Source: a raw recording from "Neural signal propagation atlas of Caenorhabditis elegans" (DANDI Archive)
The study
The authors activate single head neurons of C. elegans, one at a time, with a cell-sized two-photon spot while imaging calcium across the head, to measure how activity passes between neurons and compare this with the anatomical wiring.

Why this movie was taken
It is one excerpt from a large collection (113 wild-type-background animals, up to 40 min each, a mostly random neuron targeted about every 30 s); it was not chosen for what it shows. The animal is an immobilized, awake L4 larva, strain AML462, expressing nuclear GCaMP6s (brighter with more calcium) and the light-activated actuator GUR-3/PRDX-2 throughout its neurons. Left: fluorescence; small spots are neuronal nuclei, much larger blobs probably are not neurons. Right: dF/F against the first 7 s, orange up, blue down, saturating at ±100%, each frame averaged with the one before. Pulses: M2R at 7.5–8.0 s (53% from left, 47% from top of each panel) and OLQVR at 38.3–38.8 s (39%, 69%). A ring marks the aim from 3 s before a pulse, red during it. 119 frames, 2 per second, 0–59 s; scale not recorded. Each frame is a maximum projection of about 25 planes, so depth is lost. Motion and bleaching are uncorrected: movement gives paired orange and blue edges, and a flash only during a pulse can be laser artefact.

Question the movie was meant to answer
Does calcium change in the targeted neuron or in others after each pulse, and if so where, when and in which direction?

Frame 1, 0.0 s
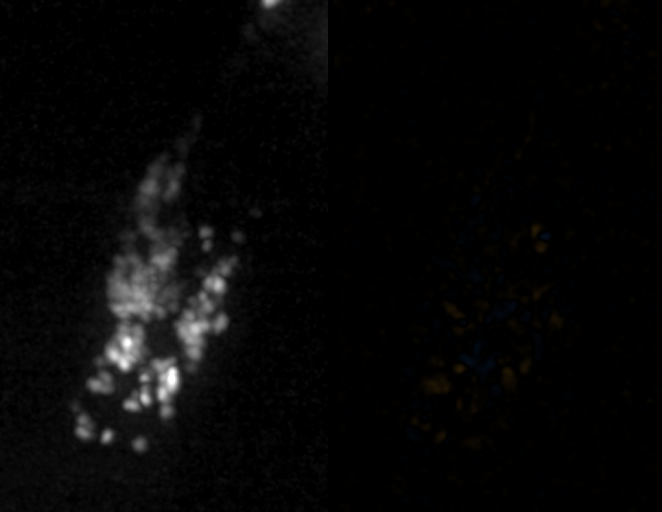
This is the head nervous system of an L4 *C. elegans*, where most neurons lie in ganglia around the nerve ring, the neuropil in which they exchange signals. GCaMP6s sits in the nuclei, so each small spot reports one neuron's calcium while its axons and synapses stay unseen. Known anatomy puts the pharyngeal motor neuron M2R in the terminal bulb and the mechanosensory OLQVR near the nerve ring's anterior side. Their aim points therefore suggest that the sparse clusters lead toward the nose, and the tapering tract toward the body, perhaps the retrovesicular ganglion and ventral cord. The large bright body at the edge is probably not a neuron.

Two-photon light should depolarize a targeted cell through GUR-3/PRDX-2. Its signal could then spread by chemical synapses, gap junctions or released peptides. M2R tests the small pharyngeal circuit, which in the connectome joins the somatic network mainly through RIP, so a wide response would be informative.

No neuron has been targeted yet. The network is near its resting baseline: dF/F is faint and scattered, with no ganglion moving together. The paired rise and fall around two nuclei behind the main ganglia looks like slight tissue movement. Nuclear brightness differs widely between cells, but this may reflect expression or overlap rather than activity.

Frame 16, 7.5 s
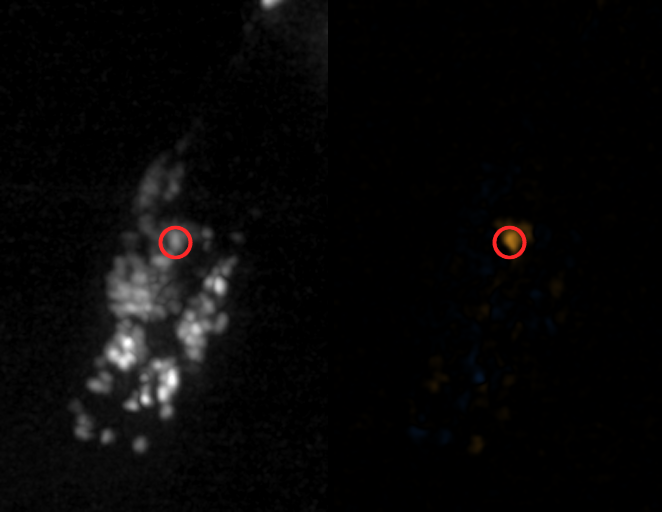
The two-photon pulse has just reached M2R, and fluorescence at the target climbs from baseline within the first pulse frame. M2R may already be taking in calcium: absorbed light should act through PRDX-2 and GUR-3 to open a depolarizing cation pathway, with voltage-gated channels adding calcium that reaches the nucleus. This frame cannot establish that, because the pulse could also excite GCaMP6s or other fluorescence directly. The sudden onset and the fainter glow spilling past the aimed cell make some laser contribution likely. A rise that outlasts the pulse would support a real response.

Before the pulse most of the network stayed quiet, and the target showed no ramp, so this change is tied to the light rather than to ongoing activity. A few cells were already changing: one nucleus in the anterior ganglion and one beside M2R lost about a third of their fluorescence in the first 7 s without moving. Their calcium was probably falling on its own, so any later decrease there should not be credited to M2R. No other ganglion has clearly joined in, and the other weak changes in the anterior nuclei switch direction from frame to frame, as expected from small movements or noise.

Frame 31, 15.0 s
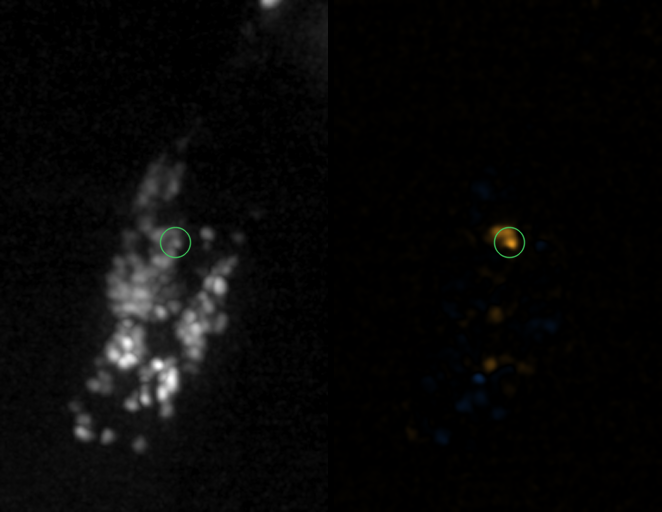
The pulse flash was mostly laser contribution: M2R's signal was back at baseline by 8.5–9.0 s, too fast for nuclear GCaMP6s to clear a real calcium load. The rise that followed has no laser on it, so it probably is calcium. A spot touching M2R on its bodyward side begins to brighten at about 10–11 s and has roughly doubled by 12.5 s. M2R itself starts to rise at about 12–13 s, overtakes it by 14.0 s and is about three times its baseline at 15.0 s.

A lag of several seconds could reflect slow peroxide-dependent signalling through PRDX-2 and GUR-3, followed by calcium reaching the nucleus. But the neighbour leading by about 2 s suggests alternatives: spillover light activated it first, it drove M2R, or both share spontaneous pharyngeal activity. One trial cannot separate these.

A few nuclei in the ganglia toward the nose also rise gradually over the same seconds. One of them lies beside a nucleus that dims, but that dimming began before the pulse and the tissue has hardly moved, so two cells changing in opposite directions is more likely than displacement. Most other neurons stay near baseline.

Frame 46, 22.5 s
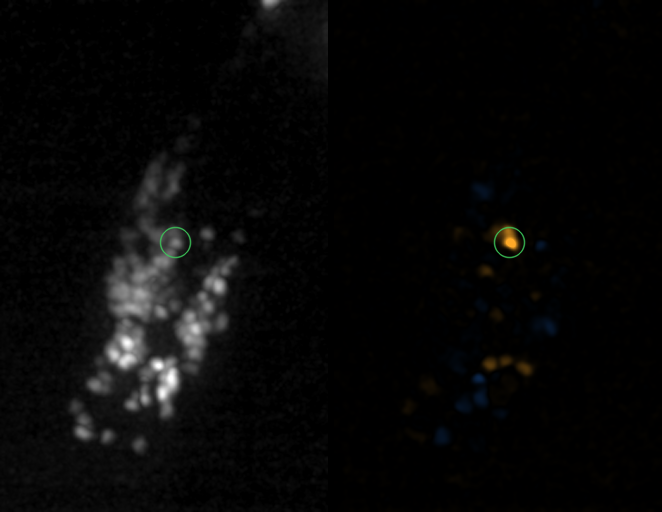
M2R is now in sustained activation. Its calcium climbs until about 17.5 s, to roughly four times baseline, then stays high through 22.5 s, nearly 15 s after the pulse. The hold suggests continued calcium entry, perhaps from lingering peroxide signalling through GUR-3 or recurrent pharyngeal drive. The bodyward neighbour led, peaked near 15–16 s and now fades while M2R holds, so the two probably are separate cells with different dynamics. The neighbour may have helped start M2R's rise, but is not matching its plateau.

Toward the nose, a small row of nuclei brightens and stays up, its outermost member about doubling, while a few single nuclei around it and in the ganglion across keep dimming. The tissue has barely shifted and each change is centred on its own nucleus, so these are probably real and opposite calcium changes, though the decreases began too early to be effects of M2R. Farther forward, another nucleus rises from about 17.5 s, peaks at 18–19 s and has lost roughly half of its gain by 22.5 s. It looks like a brief calcium transient, whether evoked or spontaneous. There is still no network-wide response.

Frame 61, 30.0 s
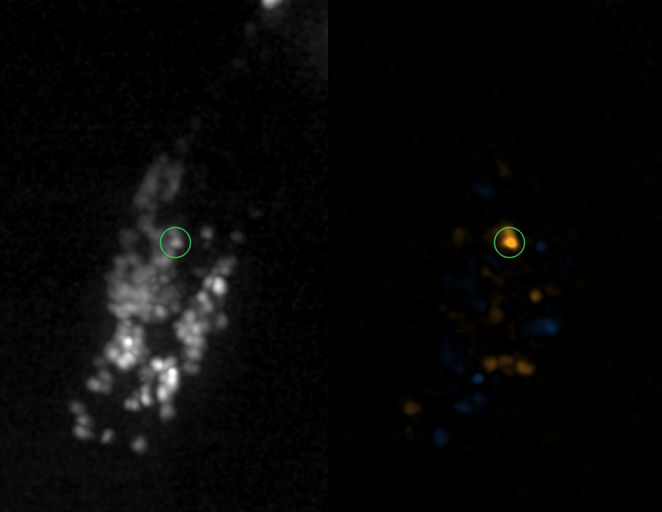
M2R remains strongly active, its calcium still about four times baseline at 30.0 s, more than 20 s after the pulse, and only slightly below its peak. Calcium entry must still nearly match clearance, whether through lingering GUR-3 signalling or recurrent pharyngeal drive. The bodyward neighbour that led the rise keeps fading and has lost about two thirds of its gain. The extra brightness that remains on M2R's bodyward edge rose and held with M2R, so it is probably M2R itself or a cell overlapping it in the projection.

At about 25.0 s the head twitches: paired gains and losses sweep the ganglia and mostly vanish by 26.0 s. The shift is a small fraction of a nucleus. Muscle contraction is the likely cause, but one twitch cannot be credited to M2R. M2R's signal rides through it, supporting real calcium.

The anterior row also stays raised, and its dimming neighbours stay low, before, during and after the twitch. That persistence argues for slow calcium changes in single cells rather than displacement. A nucleus in the ganglion across from the main cluster, modestly raised since about 18 s, brightens further at 29.0–30.0 s. This late rise is probably spontaneous. Most neurons still show no coordinated response.

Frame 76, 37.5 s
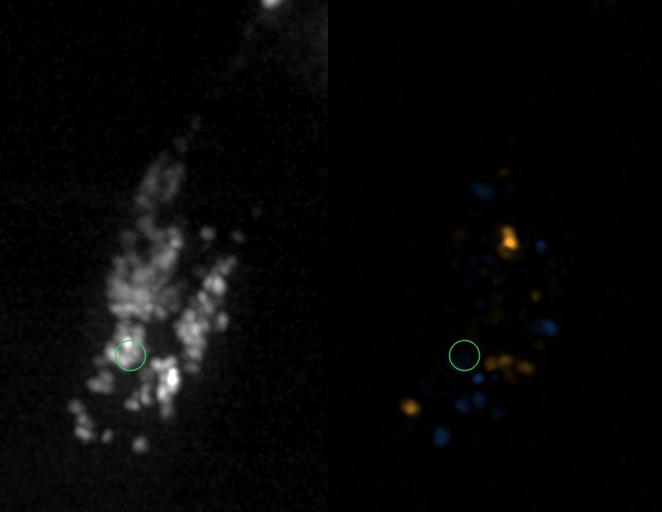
M2R is still active at 37.5 s, 30 s after its pulse, and its calcium declines only slowly, from about four times baseline to a little over three. The neighbour that led the rise is now nearly back to baseline, so it does not sustain M2R. A lobe on M2R's bodyward edge stays raised with it, without a separate time course, and the cell just noseward gains slowly. Overlap in the projection could mix these signals. So long a plateau probably needs continuing drive, but its source is unresolved.

Near the nose, one nucleus that began to brighten at about 20 s continues to do so and has roughly doubled by 37.5 s, while a separate one nearby has steadily lost about 40% of its fluorescence. Each change is centred on its own cell, so opposite calcium changes are more likely than displacement, perhaps ongoing sensory activity unrelated to M2R. The late rise across from the main cluster partly fades by 37.5 s, consistent with a spontaneous transient.

OLQVR, the next target, stays near or slightly below baseline. M2R's activity has not visibly recruited it, but its pulse will arrive in a network where M2R is already active.

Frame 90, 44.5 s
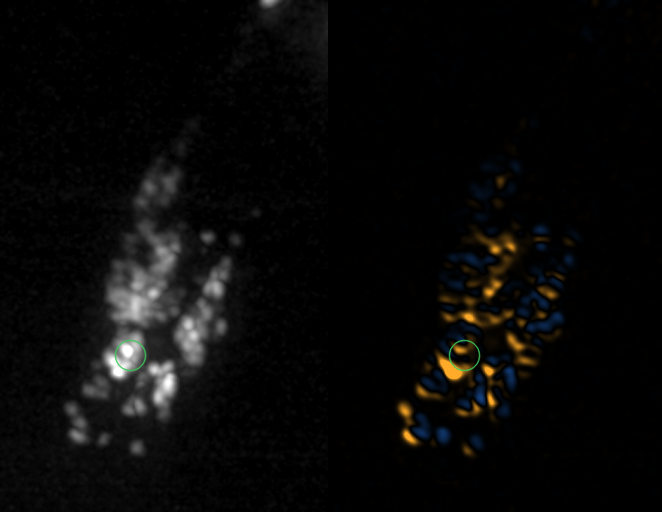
OLQVR's pulse is followed after a lag by calcium rising in the target region and in other neurons. A brief brightening during the pulse is gone by 39.0 s and is probably laser light. The nucleus just noseward of the aim then climbs from about 40.5–41.0 s, some 2–2.5 s after the pulse began and before the head moves appreciably, and it is bright by 42.0 s. Real calcium entry is therefore likely, but this could be OLQVR off the centre of the aim, a spillover-activated neighbour, or both. The lag is shorter than M2R's and would suit GUR-3/PRDX-2 signalling.

The activity is not confined to the target. Two adjacent nuclei in the main ganglion behind the nerve ring rise from about 41–42 s and have more than doubled by 43.5 s. Another, touching M2R's noseward side, follows from about 43 s, with single nuclei farther off in the main ganglion and in the ganglion across. This looks like a set of connected neurons switching on together. OLQVR may have triggered it, but the near coincidence also fits a spontaneous change of network state.

The head begins to shift noseward at about 42.0 s and has covered half its final distance by 44.5 s, so the alternating gains and losses across the ganglia are mostly displacement, which hides the recruited cells. Muscle contraction driven by the same activity is possible. M2R holds its plateau, moving with the tissue.

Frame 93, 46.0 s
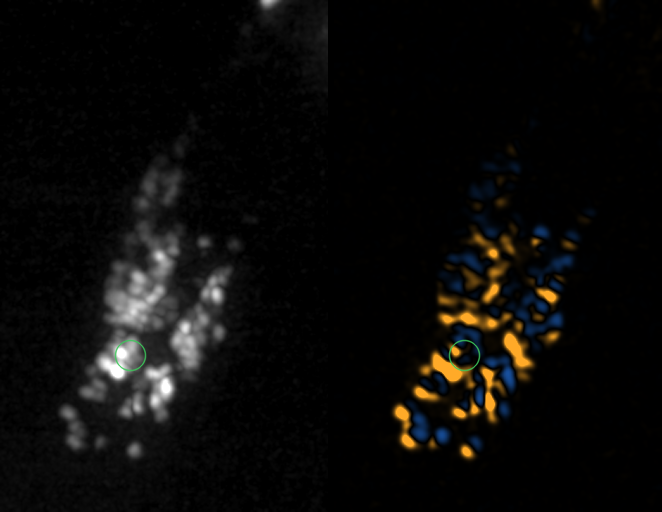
A group of neurons across the head is now strongly active together, and the head is shifting noseward as they rise. Following each nucleus through the movement, the one touching M2R's noseward side has reached between three and four times baseline, a pair in the main ganglion about three times, another there more than twice, and one in the ganglion across about twice. Most nuclei change little, so this is recruitment of a subset rather than a general brightening or a focus change. In other recordings from immobilized worms, groups of neurons make abrupt coordinated transitions that resemble motor commands, including those for backing (PMC6624016). These unidentified cells could be making such a transition, evoked by OLQVR's pulse or spontaneous.

The displacement is one smooth movement that has covered nearly 90% of its course by 46.0 s and has not sprung back as the earlier twitch did. A held muscle contraction or a slow slip of the animal would fit. Gains along leading nuclear edges beside losses on trailing edges are the displacement, and do not by themselves show calcium.

The aimed nuclei have slid partly out of the ring, so the near-baseline patch left there is not recovery. They remain bright in raw fluorescence, though which is OLQVR is still uncertain. M2R is still about three times its baseline; the much brighter nucleus just noseward of its old position is a different cell.

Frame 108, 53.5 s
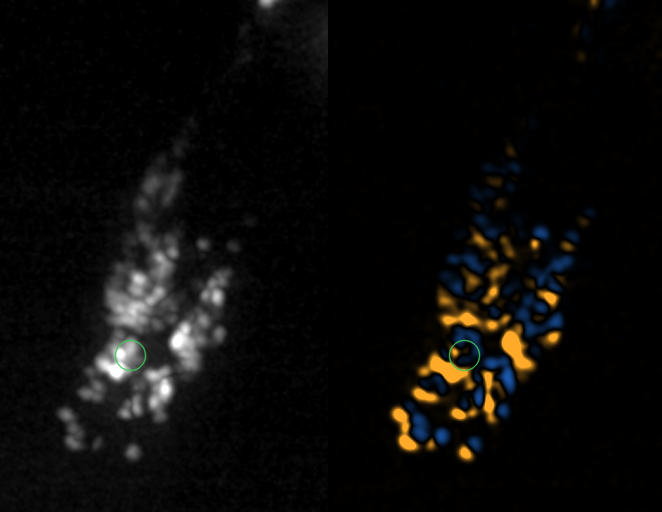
The head finishes its shift at about 47–47.5 s, roughly one nuclear diameter from where it began, and then holds its new posture. A sustained contraction or slow slip still fits better than a twitch, and slower calcium changes become readable again.

The recruited neurons now diverge. The one touching M2R's noseward side peaks at about 46 s and falls steadily, losing over a third of its gain by 53.5 s, while those in the main ganglion peak near 49 s and decline more slowly. In the ganglion across from OLQVR's target, one nucleus that began to brighten at about 45 s keeps climbing to about two and a half times baseline by 52–53 s. Staggered peaks suggest activity passing through several phases rather than one shared jolt, but the cells are unidentified and one trial cannot say what links them. From about 50–51 s a further nucleus, where the ganglia narrow bodyward into the tract, also starts to rise.

M2R itself does not switch off: its nucleus moved with the tissue and is still about three times its baseline 45 s after its pulse. Such persistence probably needs continued drive. The aimed nucleus and its noseward neighbour also remain bright 15 s after OLQVR's pulse, although the display limit hides any slow decline in the brightest cells.

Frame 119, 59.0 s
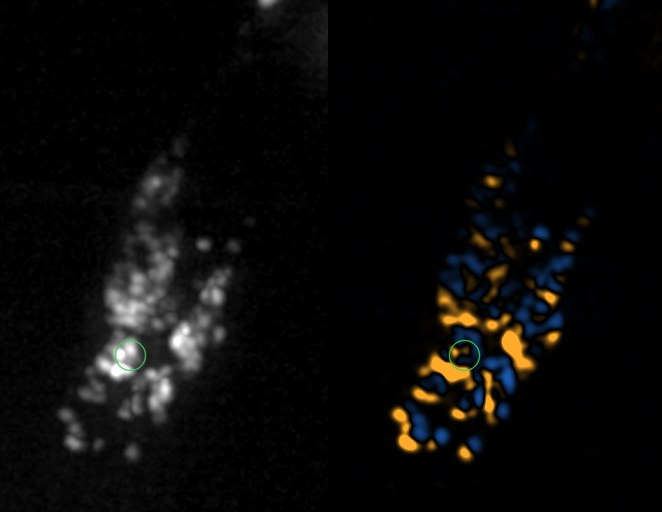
The recruited network is winding down cell by cell while the head holds its posture. The nucleus touching M2R's noseward side has fallen to about twice its baseline from a peak near four times, and the pair in the main ganglion also dims, so the fading patches there are declining activity after a shared rise. The nucleus across from OLQVR's target stays near its peak. Farther bodyward, the nucleus where the ganglia narrow into the tract keeps climbing and nearly triples by 59.0 s, while its neighbours barely move. It joins late, perhaps as a later phase of the same activity or spontaneously; one trial cannot tell.

The aimed nucleus and its noseward neighbour are still bright, about 20 s after OLQVR's pulse. Calcium is probably being held up by slow GUR-3/PRDX-2 signalling or recurrent input, though display saturation and the shift keep the responding cell's identity uncertain. M2R also remains near three times its baseline more than 50 s after its own pulse, declining only slowly.

Overall, both pulses preceded delayed, prolonged local rises. M2R's stayed largely local. OLQVR's was followed within seconds by coordinated activity in a scattered subset of neurons and by a lasting head movement, without proof that the pulse caused either.

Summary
In this immobilized worm, nuclear GCaMP6s reports each neuron's calcium. Light acting through PRDX-2 and GUR-3 should depolarize the target, which can then signal through synapses, gap junctions or peptides. Most of the network began near baseline, with a few nuclei already dimming. M2R's pulse at 7.5 s gave a brief, probably laser-derived flash, gone by 9.0 s. A neighbour touching M2R on its bodyward side brightened from about 10–11 s and M2R from about 12–13 s. M2R peaked near 17.5 s at about four times baseline and was still near three times at 59 s, probably needing continued drive, while the neighbour faded by about 36 s. Individual nuclei nearer the nose rose or fell separately. A brief head twitch came at about 25 s.

OLQVR's pulse at 38.3 s gave a brief flash and no immediate lasting response. A nucleus just noseward of the aim rose from about 40.5–41 s, two in the main ganglion from 41–42 s, and several scattered others over the next few seconds. The head shifted noseward from about 42 to 47 s and held its new posture. The recruited cells then diverged: some faded from 46–49 s, one across from the target stayed high, and one near the tract rose from about 50 s.

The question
Yes for timing, only partly for cause. Calcium rises at M2R about 5 s after its pulse and far outlasts the laser (15.0, 37.5 and 59.0 s frames), so a response is likely, though spontaneous pharyngeal activity is not excluded. In another animal of this dataset, a pulse aimed at the pharyngeal neuron M1 was also followed by a rise lagging by seconds and lasting, which suits a slow actuator. Around OLQVR, calcium rises about 2–2.5 s after pulse onset, before appreciable movement, and persists (46.0 and 59.0 s), but which cell is OLQVR is uncertain. After M2R's pulse, other changes are few: its bodyward neighbour, which leads it, a short anterior row that rises from about 14–22 s, and nuclei whose slow decreases began too early to be effects. After OLQVR's pulse, a scattered subset of neurons on both sides of the head rises by roughly two- to fourfold within about 3–8 s. That is coordinated recruitment, partly hidden in dF/F by the head movement, but one trial cannot tell an evoked response from a spontaneous change of state.

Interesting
1. M2R's neighbour brightens about 2 s before M2R. Spillover light, or a pharyngeal cell driving M2R, could explain it. I am fairly sure of the order, but not of the cause. Identify the cell, target each one separately, and repeat without GUR-3 and in synaptic-release mutants.

2. Near the nose, one nucleus brightens from about 20 s and has more than doubled by 40 s, while another loses about half of its fluorescence. This could be opposed sensory activity or inhibition. I am fairly sure the calcium changes are real, because each is centred on its own nucleus while the tissue barely moves, but not that they are linked. Test for consistent anticorrelation in long unstimulated recordings with a calcium-insensitive reference.

3. A subset of neurons and a lasting head shift begin within a few seconds of OLQVR's pulse, the first calcium rises slightly before the movement. OLQ neurons are implicated in head foraging movements (PMC3145979), and immobilized worms show coordinated transitions resembling motor commands (PMC6624016), so an evoked or spontaneous motor command is possible. I am fairly sure of the recruitment, but have low confidence in its cause, and slow slip could explain the shift. Compare repeated OLQVR and sham pulses with identified neurons, while imaging head-muscle calcium.

